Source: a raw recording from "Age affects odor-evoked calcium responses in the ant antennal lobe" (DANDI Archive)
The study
The authors image odour responses in the antennal lobe of living clonal raider ants (Ooceraea biroi) and ask whether odour coding differs between young, nurse-like workers (about two weeks old) and older, forager-like workers (about two months old). Ants receive five general odorants or two alarm pheromones, at 3% or 48% in paraffin oil, or the solvent.

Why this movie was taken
It is one of many recordings in that comparison, not chosen for what it shows. An 18-day-old clonal line B worker is given 48% 4-methyl-3-heptanone, an alarm pheromone, triggered from 2.4 to 7.4 s. GCaMP6s reports calcium in Orco-positive olfactory sensory axons in the glomeruli of the right antennal lobe; up is lateral, right anterior. Two-photon volumes are 1.21 s apart: 40 frames, 0 to 47.18 s, 0.385 µm per pixel. Top row: mean of 4 planes 25-70 µm deep; bottom row: mean of 4 planes 85-130 µm deep. Left: fluorescence, with separate contrast per row. Right: dF/F against the first 3 volumes (dark grey none, brighter a rise, black a fall). Only 8 of 33 planes are used, so some glomeruli are missed. Planes are aligned in x and y only; depth shifts can cause flicker or mottling, and bleaching slow dimming.

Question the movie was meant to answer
Does calcium in the glomeruli change around the odour pulse, and if so where, when and for how long?

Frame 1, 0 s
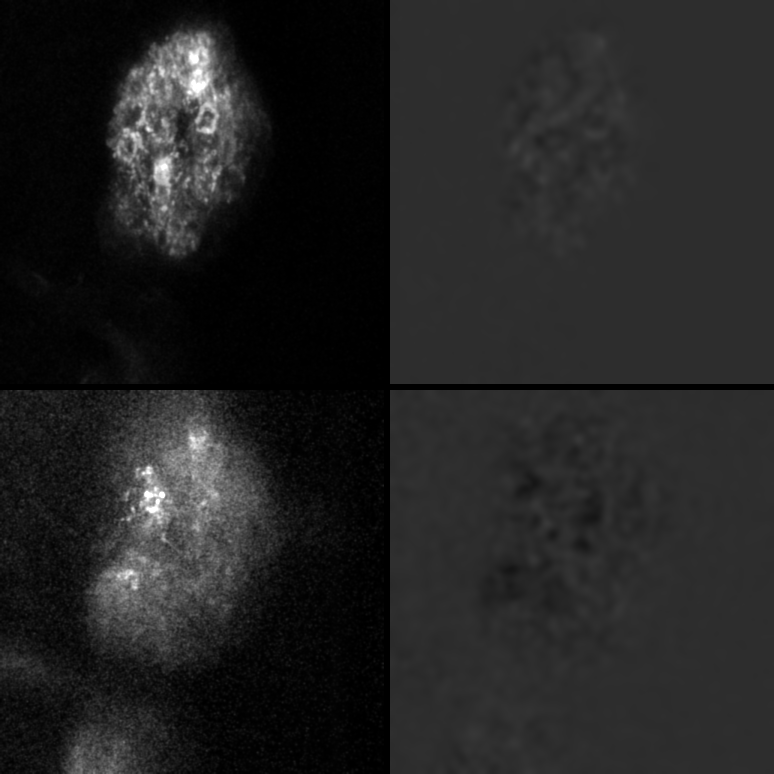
The antennal lobe is at rest, about 2.4 s before the alarm pheromone is triggered. Orco-positive sensory neurons in the antenna send axons here, and in insects neurons expressing the same receptor generally converge on one glomerulus, where they synapse onto projection neurons and local interneurons. Clonal raider ants have roughly 500 glomeruli, so an odour can be encoded by which of these compartments become active. When odorant opens receptor-Orco channels, spikes reach the terminals, calcium enters through voltage-gated channels, and GCaMP6s brightens; the signal therefore reports sensory input, not projection neuron output.

In the shallow planes, axon terminals fill a densely packed mosaic. Some form hollow rings, probably because the axons occupy the glomerular rim and leave an unlabelled core. A few compact terminals shine more strongly, one group toward the lateral edge and one near the centre, which could mean higher resting calcium, more GCaMP6s or denser axons. Deeper, scattering leaves a haze with clustered bright puncta.

The dF/F is nearly flat, as expected of a volume that helps define the baseline. Its faint mottling, including darker deep patches, is probably noise or slight depth shift. The test is whether 4-methyl-3-heptanone recruits few or many glomeruli, and how long their calcium stays raised.

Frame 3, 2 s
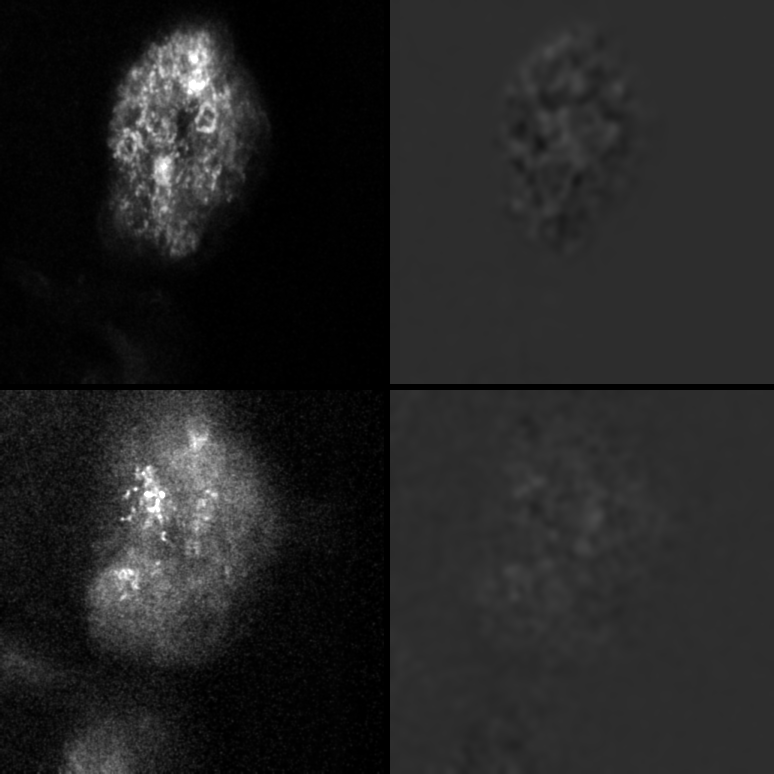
The sensory axons are still at rest, with no glomerulus standing out as activated. This volume falls at the 2.4 s trigger, but odorant must still reach the antenna, open receptor channels and evoke spikes before calcium builds up in the terminals, so a response is probably still to come. This volume is also part of the baseline, so any very early rise would be partly hidden.

The lobe itself shifts in depth before any odour. At 1 s the ring of axons at the posterior edge of the shallow mosaic is crisp and the one beside the central bright terminals is broken up; by 2 s the central ring has formed, the posterior ring is less distinct, and extra deep puncta have come into view. The deep patches that were slightly dark at 0 s are now slightly bright, which this movement explains better than calcium. Other recordings of this ant open with a similar shift, so it may be settling at the start of imaging. A real odour response should exceed this flicker, fill whole glomeruli and persist over several volumes.

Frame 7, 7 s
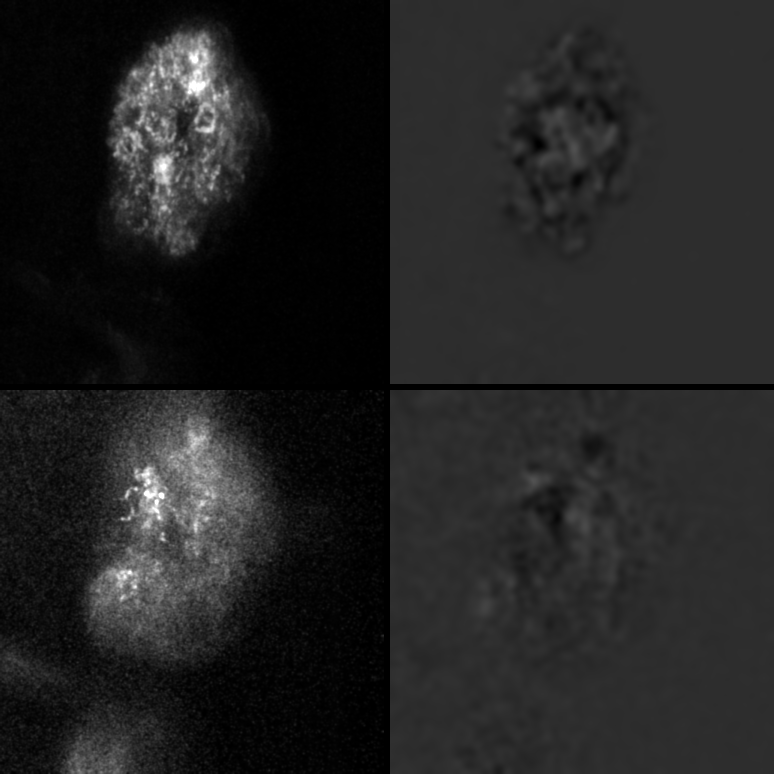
The sensory axons have now had almost the whole nominal alarm pheromone pulse, yet no glomerulus in these planes shows a clear calcium rise. The odour may only just have arrived: in other ants of this study given the same pulse, responding glomeruli first brighten at about 7-8 s. Small rises here still sit beside falls. Deep in the lobe, a string of terminals anterior to the main cluster brightened at 5-6 s and then faded by 7 s, while the main cluster and the lateral terminals dimmed progressively. In the shallow planes, a central patch has strengthened since about 5 s, but the terminals around it dimmed together.

This pairing fits a gradual depth shift better than receptor-driven input, although weak excitation in the central patch or the anterior string remains possible. Inhibition of resting firing could also lower terminal calcium, but cannot be separated from movement here. The spot to watch is at the lobe's posterior-medial edge, where a small patch has begun to rise by 7 s, still too faintly to call. Other work in this species found that alarm pheromones activate only a few glomeruli, so few responders would be expected.

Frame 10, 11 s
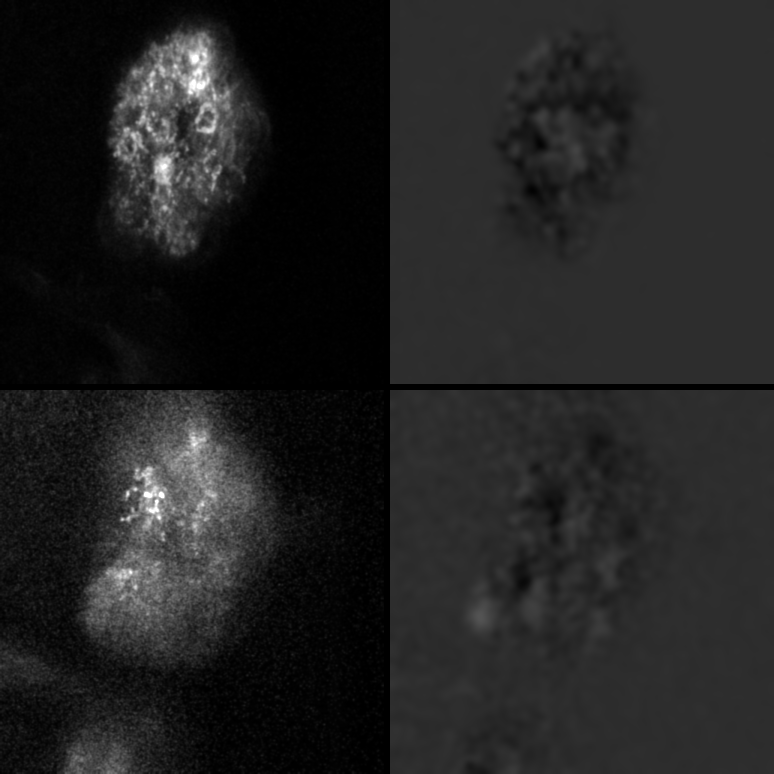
One glomerulus now probably answers the alarm pheromone: a compact patch at the deep posterior-medial edge strengthens steadily from 7 to 11 s, reaching about 70% above its resting fluorescence while the haze around it changes by about 10% or less. It is 5-8 µm across, roughly glomerular, and its dim resting level mutes it in the dF/F view. Although the pulse nominally ended at 7.4 s, other ants given the same pulse begin responding at 7-8 s and are still high several seconds later, so this timing fits odour reaching the antenna late.

Tissue is also moving: the neighbouring bright terminals thin from a cluster to a short string and dim, while the lobule's edge bulges slightly outward. Movement may add to the rise but is unlikely to be all of it. In a second recording of this ant with the same pheromone, a patch brightens at nearly the same place and time; in one with ethanol, deep terminals dim too but no patch appears.

A fainter rise just anterior to the patch, and another in the deep anterior terminals from 8 s, also recur with the pheromone but are too weak here to be sure. Most shallow terminals dim further, through drift, bleaching or reduced resting firing.

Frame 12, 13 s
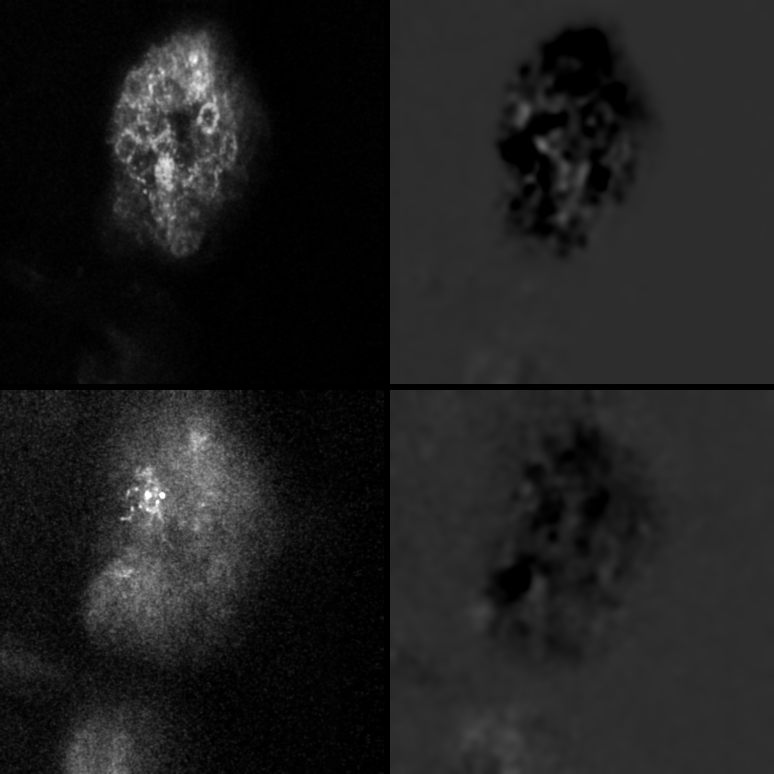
The whole antennal lobe appears to move in depth between 12 and 13 s, so different parts of its glomeruli now lie in the imaged planes. The shallow axons change anatomy: a ring near the centre is lost, the unlabelled gap beside it widens, and other glomerular outlines sharpen. Calcium alters the brightness of terminals but would not redraw their arrangement within one 1.2 s volume. The steep dF/F falls, strongest in the lateral shallow terminals and the deep posterior string, are therefore mainly displacement, not inhibition. Muscle contraction or haemolymph pulsation could move the brain. The mosaic partly resembles its arrangement at 1 s, before the pulse, so a shift in this direction does not require the alarm pheromone, though the cause may differ.

The posterior-medial patch weakened slightly at 12 s and drops further with the jolt, but so does the tissue around it: the patch stays about 25-30% above its own baseline while the adjacent haze falls about 20% below. Its calcium is therefore probably still raised, and this dip is not the decay of the response. The fainter rise just anterior to it is mostly lost with the shift.

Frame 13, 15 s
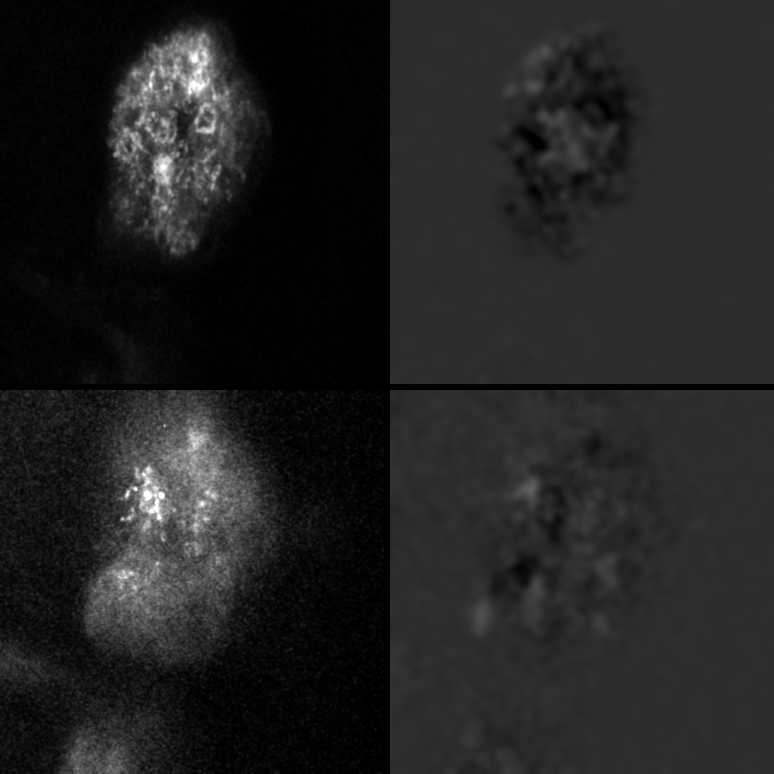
The antennal lobe has moved most of the way back toward its earlier depth, so the sensory terminals seen before the jolt return to the imaged planes. In the shallow mosaic, the hollow ring near the centre reappears and the unlabelled gap beside it narrows; deeper, the puncta anterior to the main cluster come back. As this anatomy is restored, the steep dF/F falls largely lift. Bleaching could not reverse like this, and inhibition would not redraw glomerular outlines, so this supports displacement, probably from a brief muscle contraction or fluid movement.

The deep posterior-medial patch is again about 60% above baseline, some 7 s after the nominal end of the pulse. The shallow mosaic now closely matches its arrangement during the pulse, at 4-6 s, when the patch was raised by only about 10% or less. The same tissue depth with much brighter terminals favours lingering pheromone-evoked calcium over displacement. Elsewhere the return is incomplete: the deep posterior string stays below baseline, the shallow central patch stands among dimmer neighbours, and a mild rise at the posterior side of the deep main cluster is probably residual offset.

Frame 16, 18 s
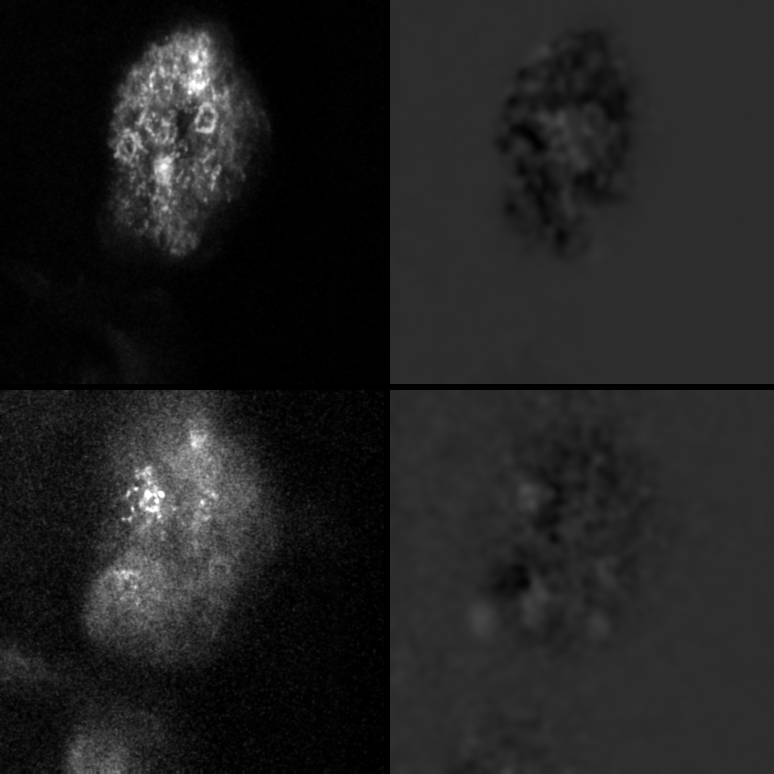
One deep posterior-medial glomerulus stays raised almost 11 s after the pulse nominally ended, consistent with a slow alarm-pheromone response. The patch wavers, about 30% above baseline at 16 s, 50% at 17 s and 40% at 18 s, while the haze around it stays near its resting level. Responders in other ants given this pulse also stay high for 10 s or more, so persistent firing, slow odour clearance or lingering terminal calcium are all plausible. A weaker rise persists just anterior to it, with the dimmed posterior string between them.

The wavering is probably movement superimposed on calcium. The hollow ring at the posterior edge of the shallow mosaic is crisp at 16 s, when the patch is weakest, then blurs at 17 s and is partly sharp at 18 s; puncta in the deep main cluster now outline a small ring. The rise at that cluster's posterior side fades and then returns faintly and more diffusely, as expected of a small depth shift.

Most shallow terminals remain below baseline, and the mild lateral-posterior rise present at 15 s is gone. The central patch still stands out mainly because its neighbours are dimmer, probably through residual offset with some bleaching; reduced resting firing remains untested.

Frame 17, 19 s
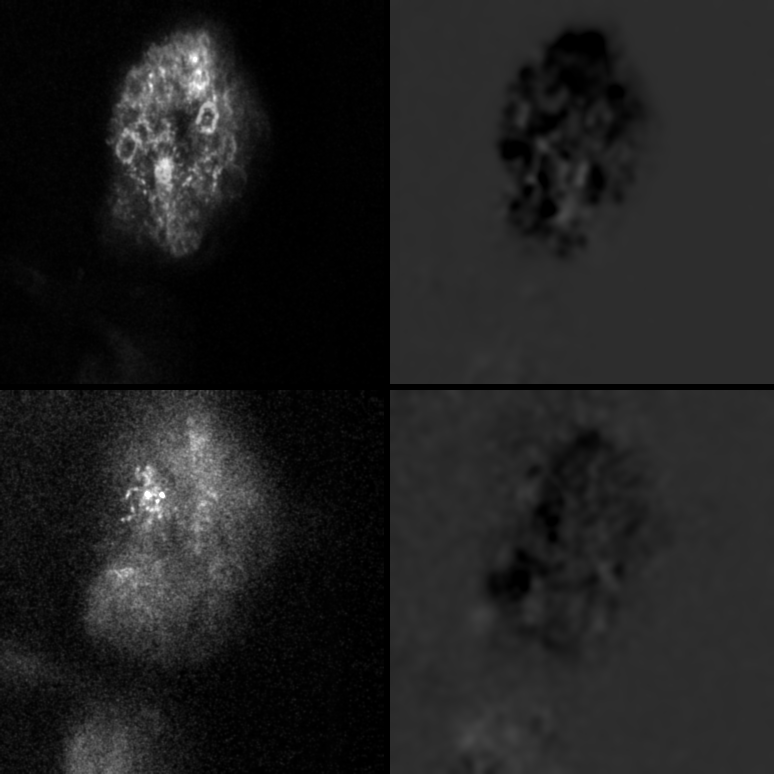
The antennal lobe jolts in depth a second time, about 6 s after the first, again bringing different parts of its glomeruli into the imaged planes. The shallow terminals are redrawn much as at 13 s: the hollow ring near the centre breaks up, the unlabelled gap beside it widens, and a faint ring of axons appears at the anterior-medial edge. Deeper, the small ring of puncta in the main cluster is lost and the posterior string shrinks. The widespread dF/F falls, strongest in the lateral and posterior shallow terminals, are therefore mostly displacement rather than inhibition.

The deep posterior-medial patch dims with everything around it but does not return to rest: it is still about 25% above baseline while the adjacent haze is about 13% below. The shallow mosaic now closely matches its arrangement at 1 s, before any odour, when this patch was only slightly above its resting level. That difference favours calcium persisting in this glomerulus beneath the movement. Narrow shallow rises beside sharp falls are what shifted axons would produce, and do not suggest firing.

The repeat probably reflects recurring muscle contraction or haemolymph movement; two jolts cannot establish a rhythm or a link to the alarm pheromone.

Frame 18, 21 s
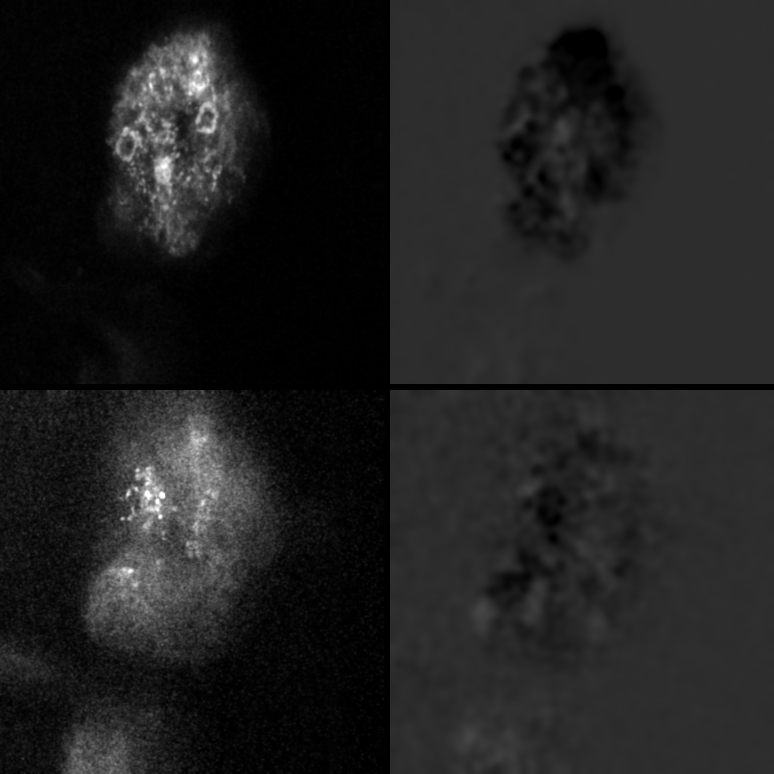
The antennal lobe is again moving back toward its earlier depth after a jolt, so most of the change is recovery of position rather than a new calcium response. Terminals fill back in near the centre of the shallow mosaic and narrow the unlabelled gap. Deeper, puncta reappear anterior to the main cluster and the posterior string brightens slightly. The steep dF/F falls ease as this anatomy returns, which bleaching or receptor-driven inhibition would not explain together.

The deep posterior-medial patch brightens again to about 40% above baseline, with a fainter neighbour, about 13 s after the pulse. It recovers by much the same amount as the haze around it, so its lead over that haze has changed little. A glomerulus holding raised calcium and carried by the movement would behave this way.

Recovery is uneven: the most lateral shallow terminals stay far below baseline, as do parts of the deep main cluster and posterior string. Residual offset, perhaps a slight tilt, with some bleaching is likely; reduced resting firing there cannot be excluded. No shallow glomerulus shows a convincing alarm-pheromone response.

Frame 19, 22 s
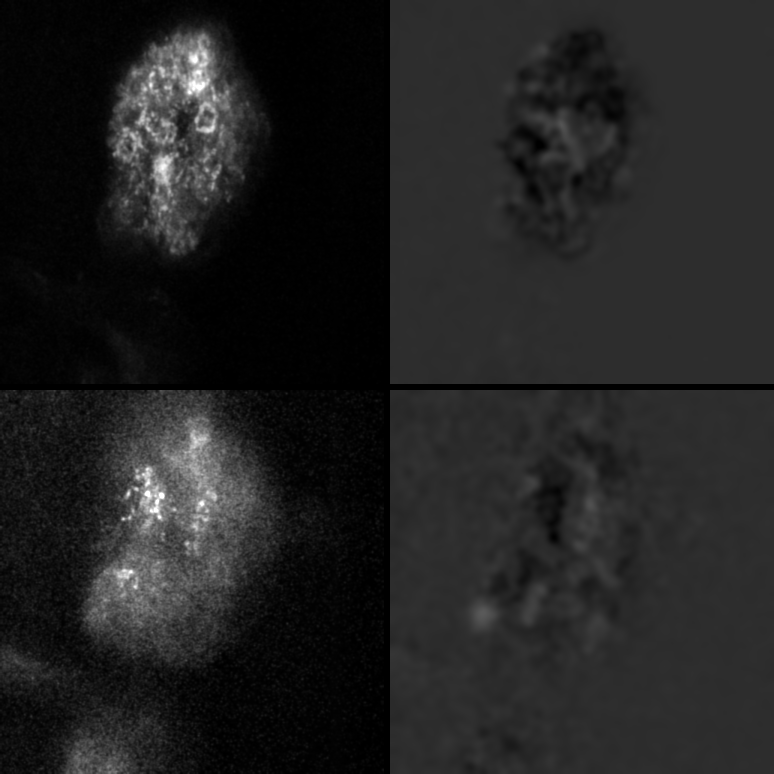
The antennal lobe completes most of its return from the second jolt, and its posterior-medial glomerulus is still clearly raised almost 15 s after the pulse ended. In the shallow mosaic, the hollow ring near the centre re-forms while the ring at the posterior edge loses its crisp outline. The most lateral terminals recover much of their steep fall within one volume, so their lag at 21 s was mainly incomplete return; bleaching or lost resting firing explains little of it.

The deep posterior-medial patch becomes compact and reaches nearly 80% above baseline for this one volume. The sudden step is probably a favourable depth added to calcium that was already high, since the surrounding haze and the puncta anterior to the main cluster brighten at the same moment. Spontaneous firing cannot be excluded, but the patch has been raised since 8 s, which favours one long response to the pheromone over a new event.

The new shallow rises are narrow ridges lying between falls, as expected when axon-rich rims are slightly displaced, whereas a driven glomerulus should brighten as a unit. Deeper, the posterior string widens again into a small cluster.

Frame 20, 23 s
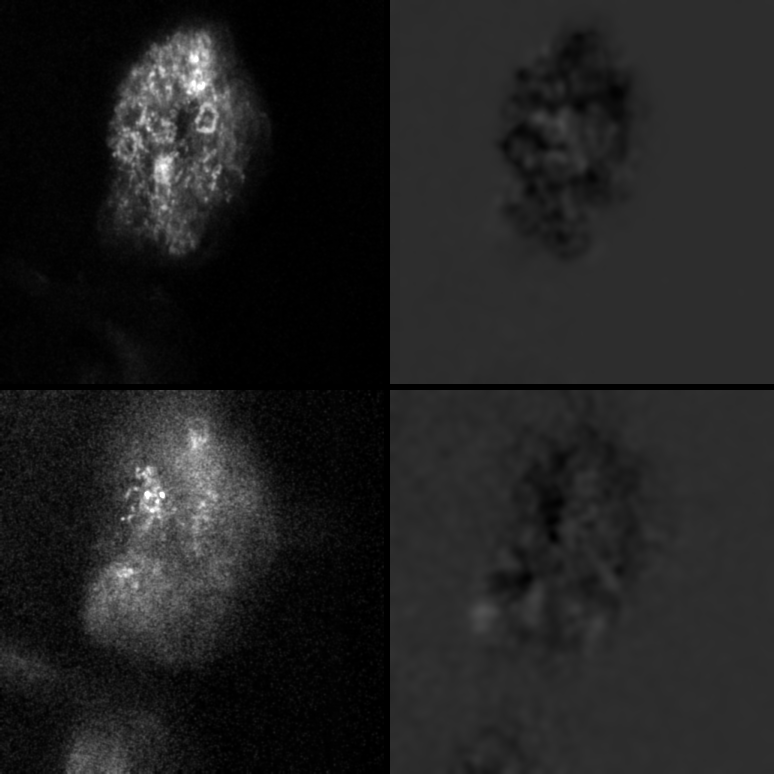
The antennal lobe keeps shifting slightly in depth after the second jolt, while the posterior-medial glomerulus stays raised nearly 16 s after the pulse ended. Deep in the lobe, the puncta anterior to the main cluster fade into haze and their mild dF/F rise disappears, while puncta within the main cluster again outline a small ring, as they did at 18 s. This regrouping within one volume suggests the tissue is settling near its pre-jolt offset, after passing through a slightly different depth at 22 s.

The posterior string shrinks back to a compact group and falls further below baseline. The posterior-medial patch beside it drops from its brief peak to about 50% above baseline, close to its level before the jolt. Its return to that level, not to rest, fits sustained calcium with movement added on top. In the shallow mosaic, the narrow rises at 22 s mostly flatten and many terminals dim. A driven glomerulus would not be expected to lose its signal this way; bleaching may add to the dimming.

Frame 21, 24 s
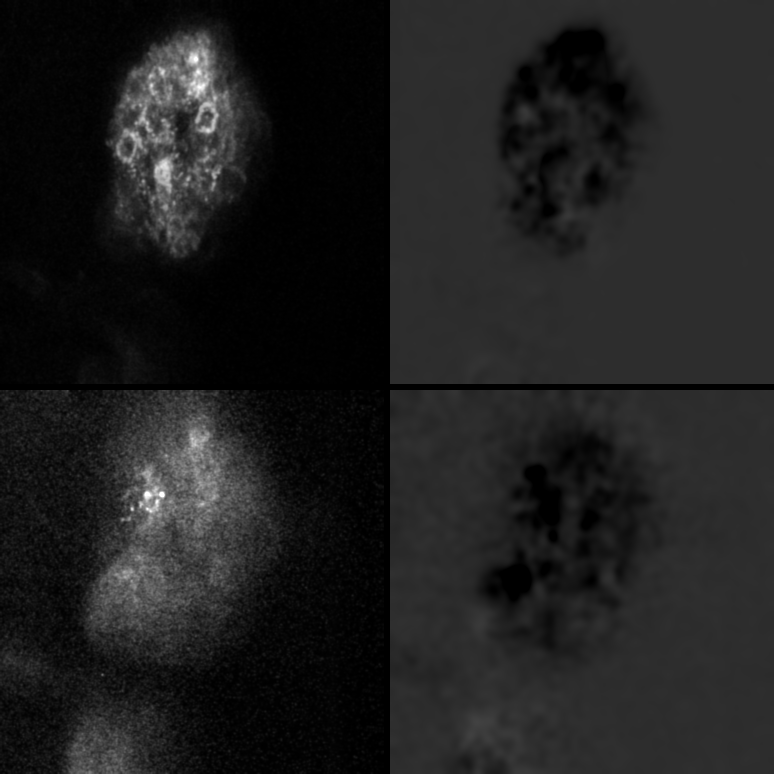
The antennal lobe jolts in depth a third time, about 5 s after the second, bringing different parts of its glomeruli into the imaged planes. The shallow axons again redraw their anatomy: the hollow ring near the centre breaks up, the unlabelled gap beside it widens, the ring at the posterior edge sharpens, and the faint anterior-medial ring seen at 19 s returns. Deeper, the posterior string dissolves into haze and the main cluster loses its upper puncta. The steep dF/F falls here and in the lateral shallow terminals are therefore mainly displacement, not inhibition.

The deep posterior-medial patch dims strongly but remains slightly above baseline, by about 13%, while the haze around it falls about 17% below. Its lead over its surroundings is smaller than in the earlier jolts, which could reflect calcium slowly declining, or the patch moving further out of the imaged planes.

Tissue medial to the lobe also gains a mild rise beside a fall, suggesting wider brain movement. Recurrence at roughly 5-6 s intervals suggests repeated muscle contraction or haemolymph pumping. A second recording of this ant with the same pheromone contains no jolts this large, so they are not a consistent effect of the odour.

